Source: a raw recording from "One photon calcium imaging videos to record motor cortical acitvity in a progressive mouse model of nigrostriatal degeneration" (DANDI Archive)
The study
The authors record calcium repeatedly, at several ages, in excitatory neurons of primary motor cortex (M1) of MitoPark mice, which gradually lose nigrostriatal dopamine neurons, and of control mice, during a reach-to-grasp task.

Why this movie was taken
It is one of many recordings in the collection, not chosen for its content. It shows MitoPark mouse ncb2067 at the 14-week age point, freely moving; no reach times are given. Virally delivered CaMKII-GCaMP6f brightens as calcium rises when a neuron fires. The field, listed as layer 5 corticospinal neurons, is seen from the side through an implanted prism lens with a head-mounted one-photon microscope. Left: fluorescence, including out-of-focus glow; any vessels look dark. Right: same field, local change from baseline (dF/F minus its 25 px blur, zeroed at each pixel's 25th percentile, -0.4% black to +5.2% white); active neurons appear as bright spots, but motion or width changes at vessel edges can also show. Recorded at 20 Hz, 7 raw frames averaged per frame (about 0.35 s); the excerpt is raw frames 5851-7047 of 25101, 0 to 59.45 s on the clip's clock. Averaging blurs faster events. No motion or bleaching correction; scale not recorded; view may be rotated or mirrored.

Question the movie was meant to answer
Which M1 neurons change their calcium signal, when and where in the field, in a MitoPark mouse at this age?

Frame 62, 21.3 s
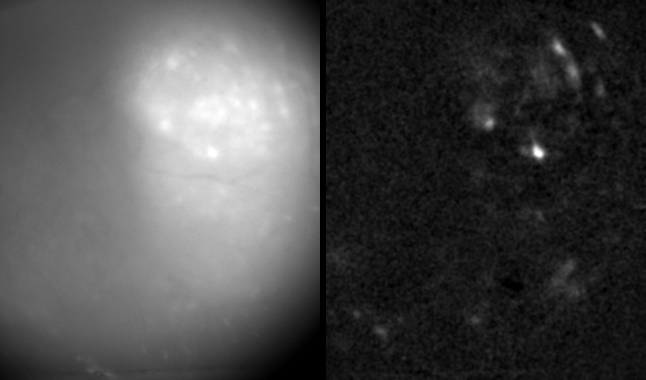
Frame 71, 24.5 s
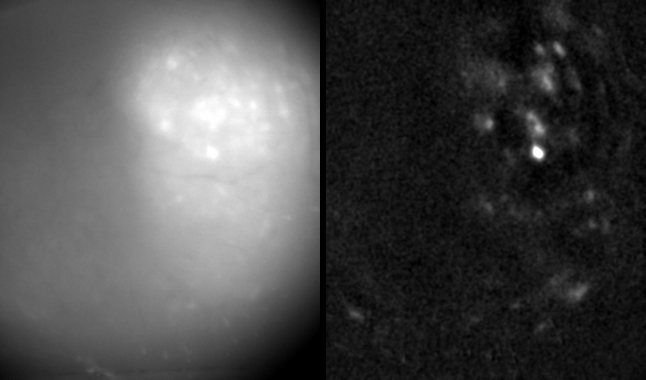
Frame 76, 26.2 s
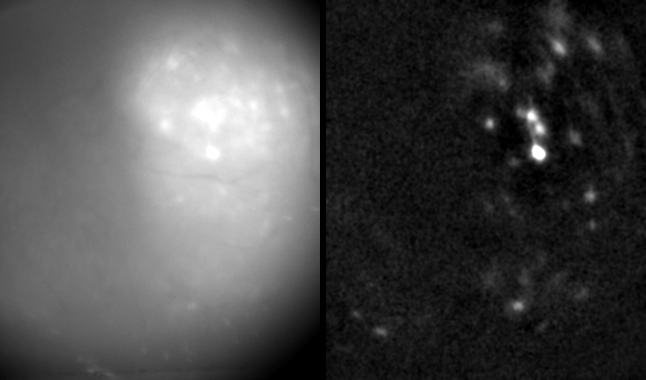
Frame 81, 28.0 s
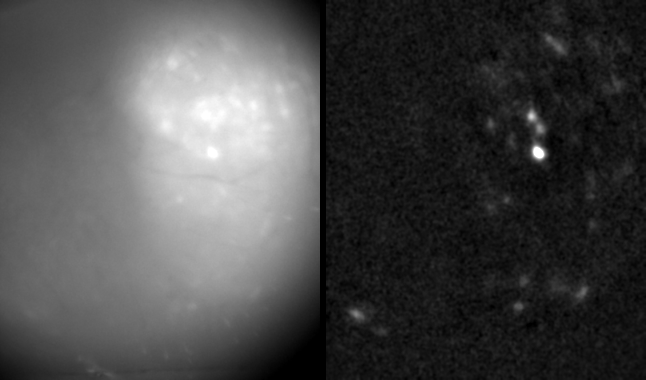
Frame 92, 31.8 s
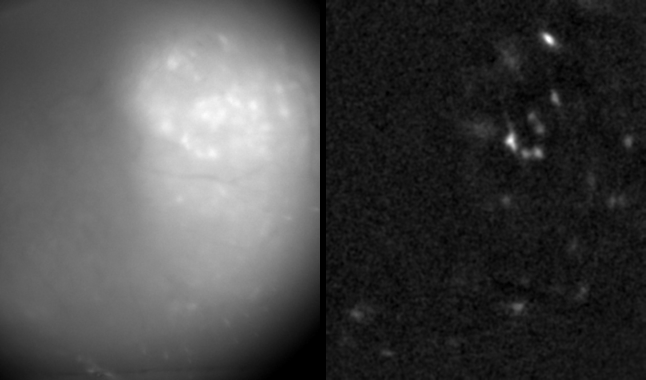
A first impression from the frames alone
Topward processes look strongest early in a bout and fade while the soma is still bright. The movie shows this in several cells. The long process of the pyramidal neuron beyond the vessel is traceable farthest at 41.3 s, when its soma is only moderately bright. At 42.3-44.1 s the soma is brighter but the far part is fainter, and by 45.5-45.8 s the process is nearly gone. The neuron just beyond the vessel shows thin processes at 45.5-45.8 s and none at 47.6 s, although its soma is still very bright. The triangular neuron's process is longer at 30.4 s than at 32.2 s. A visibility threshold alone predicts that the process tracks the soma, so the dendrite-to-soma ratio probably falls during a bout. Possible causes are spikes invading the dendrite less as a train continues, a dendritic calcium event at bout onset, or faster clearance in thin dendrites while spiking slows. Other work shows that backpropagating spikes can attenuate during trains. Display saturation of the soma limits the comparison.

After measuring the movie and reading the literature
Nerve-cell branches dim before their cell bodies
In five of seven motor-cortex cells with a measurable thin branch, all five from one parkinsonian mouse, the branch's calcium glow fades sooner than the cell body's, so at equal cell-body brightness the branch is clearer on the way up than on the way down; faster calcium clearance in thin branches would explain this but was not tested directly.

What could not be tested comes first. No spikes, voltage or full-rate traces are available, so the cause is inferred, and nothing here can be tied to dopamine loss.

What is seen: a thin process, probably a dendrite, lights up with its cell body and then fades sooner. At equal soma brightness the process is weaker on the fall in 5 of 7 hand-traced cells, all from one mouse (3 at 14 weeks, 2 at 18 weeks). A sixth, in a control mouse, shows it weakly in one of two processes. A seventh, contaminated, goes the other way. In the clearest case, near soma level 20, the process reads 3.37±0.15 rising and 0.45±0.10 falling.

The reader's wording needs narrowing. "Strongest early" holds in 2 of 3 testable cells; in the neuron just beyond the vessel the process peaks one frame after the soma. In the neuron beyond the vessel the middle of the process holds its brightness until about 44 s while the soma grows, so only the ratio falls early, and the farthest part is distorted by a neighbour. The border neuron is untestable. An unselected automated list is weak support: 17 candidates higher on the rise, 8 on the fall, 17 neither, 3 untestable.

Could processing have made it? Averaging seven raw frames blurs over 0.35 s, too short for differences lasting seconds, though it hides the true onset order. The clipped right-hand projection would exaggerate the effect, so I used the left panel. The 60 s excerpt gives one main bout per cell. Light from other depths can add to the soma or the process, and 8-bit video limits faint signals. Motion and focus are unlikely causes.

Faster decay in the process is the simplest account. It beats a proportional process in 5 of 6 fitted cells whatever soma decay is assumed. Against attenuation without faster decay it wins at every setting in only 3 (the second control-mouse-type case is undecided), and in two cells the order reverses if soma decay is set 40% shorter. Clearance is also incomplete: one cell's small events leave its process nearly dark, while another cell's late process is brighter than predicted. Small events in the triangular neuron and the one beyond the vessel do enter their processes, so I dropped a general small-event rule. Extra attenuation helps in 2 of 6 cells.

The nearest opened paper, PMC6974354, already states that dendritic kinetics are faster than somatic in layer 5 neurons and that small events attenuate; PMC6664352 gives the volume argument. I found no dendritic analysis in the passages read of the source preprint. What remains new is only the setting. The practical value is modest: a process visible only on the rise should not be taken for a separate neuron.

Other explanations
(1) Display threshold or soma saturation: the matched-level difference persists in the left panel, where P never clips. c20's soma clips in at least one pixel in its window. 0.03.

(2) Drift or defocus: shifts 0.35 px or less, soma not broadened on the fall in 4 of 4 cells. 0.05.

(3) Background subtraction or a neighbour: really distorts P beyond 60 px and the far end of V's path. With an unrefined path c27's contrast shrinks to 1.13 against 0.56. 0.05 for proximal effects.

(4) Pure attenuation during the bout, same decay: worse than fast decay in V, c20 and c27 at every setting, but not excluded in P and tri, where it wins if soma decay is 40% shorter. 0.15.

(5) Dendritic calcium event at bout onset: P and tri exceed the clearance prediction early; but tri's process rises again at its second soma peak and V's peaks after the soma. 0.1 as a contributor.

(6) Weak events fail to enter the process: P shows it, but tri's small event at frames 18-19 (1.00 predicted, 1.08±0.32 seen) and V's at 112-114 (1.67, 2.30±0.44) do not. Seen in 1 of 3 cells; soma-only light from an overlying cell in P is not excluded. 0.15.

(7) Indicator saturation in the dendrite: would make it outlast the soma, opposite to what is seen (inference). 0.02.

(8) A crossing fibre of another cell: possible in single cells, unlikely in all five. 0.05.

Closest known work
Nearest: PMC6974354 (opened by keyword passages). Layer 5 V1 neurons, two-photon GCaMP6s, awake mice. It states that rise and decay were slower in the soma than in the dendrites, attributes differing decay times to buffering (citing two 2019 papers), and reports that about 40% of somatic events, mainly small ones, attenuate with distance. Same: faster dendritic kinetics. Different: M1, one-photon prism, GCaMP6f, freely moving mouse. Left as new: only the setting, and the process-to-soma ratio followed within single bouts in a few cells.

PMC6664352 (opened by keyword passages). Review: the somatic decay constant should exceed that of the proximal apical dendrite because of the larger cytosolic volume (about 150% in one study). Same direction; the fitted gap here is larger (2.4-3.7 fold in P, tri and V) and depends on the assumed soma decay.

PMC3812867 (search abstract only). Backpropagation delay adapts with stimulation in layer V dendrites; electrical, not calcium.

PMC10192216 (search abstract only). Dataset of somata and apical dendrites over days; no within-bout ratio in the abstract.

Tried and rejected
- Right-panel soma traces: clipped.
- P's path beyond about 55 px: neighbour in the background flank; the top end is motion- and neighbour-contaminated.
- Unselected automated list over all six movies, process-to-soma ratio rising against falling: 45 candidates, 17 higher on the rise, 8 higher on the fall, 17 no difference, 3 untestable. Per movie, higher on rise/higher on fall: main 5/1, other5 7/2, other4 3/4, other2 2/0, other3 0/1; other6 had none. Many are adjacent cells, vessel-edge motion or out-of-focus fibres, so this is weak support at best and runs the other way in other4 and other3.
- Manual paths in other5: c33up unusable (unstable background, negative values); c29dn 0.25±0.18 rising against 0.89±0.10 falling, contaminated but against the claim; c31 downward process no clear fall.
- A hotspot on tri's path at frames 107-109, about (y122, x183), is a separate spot and lies outside the fits.
- First-draft claim that small events generally fail to enter the process: rejected for tri and V.
- No MitoPark-versus-control comparison is possible. Full-rate 20 Hz and whole-session tests could not be run: only the averaged clips are available.

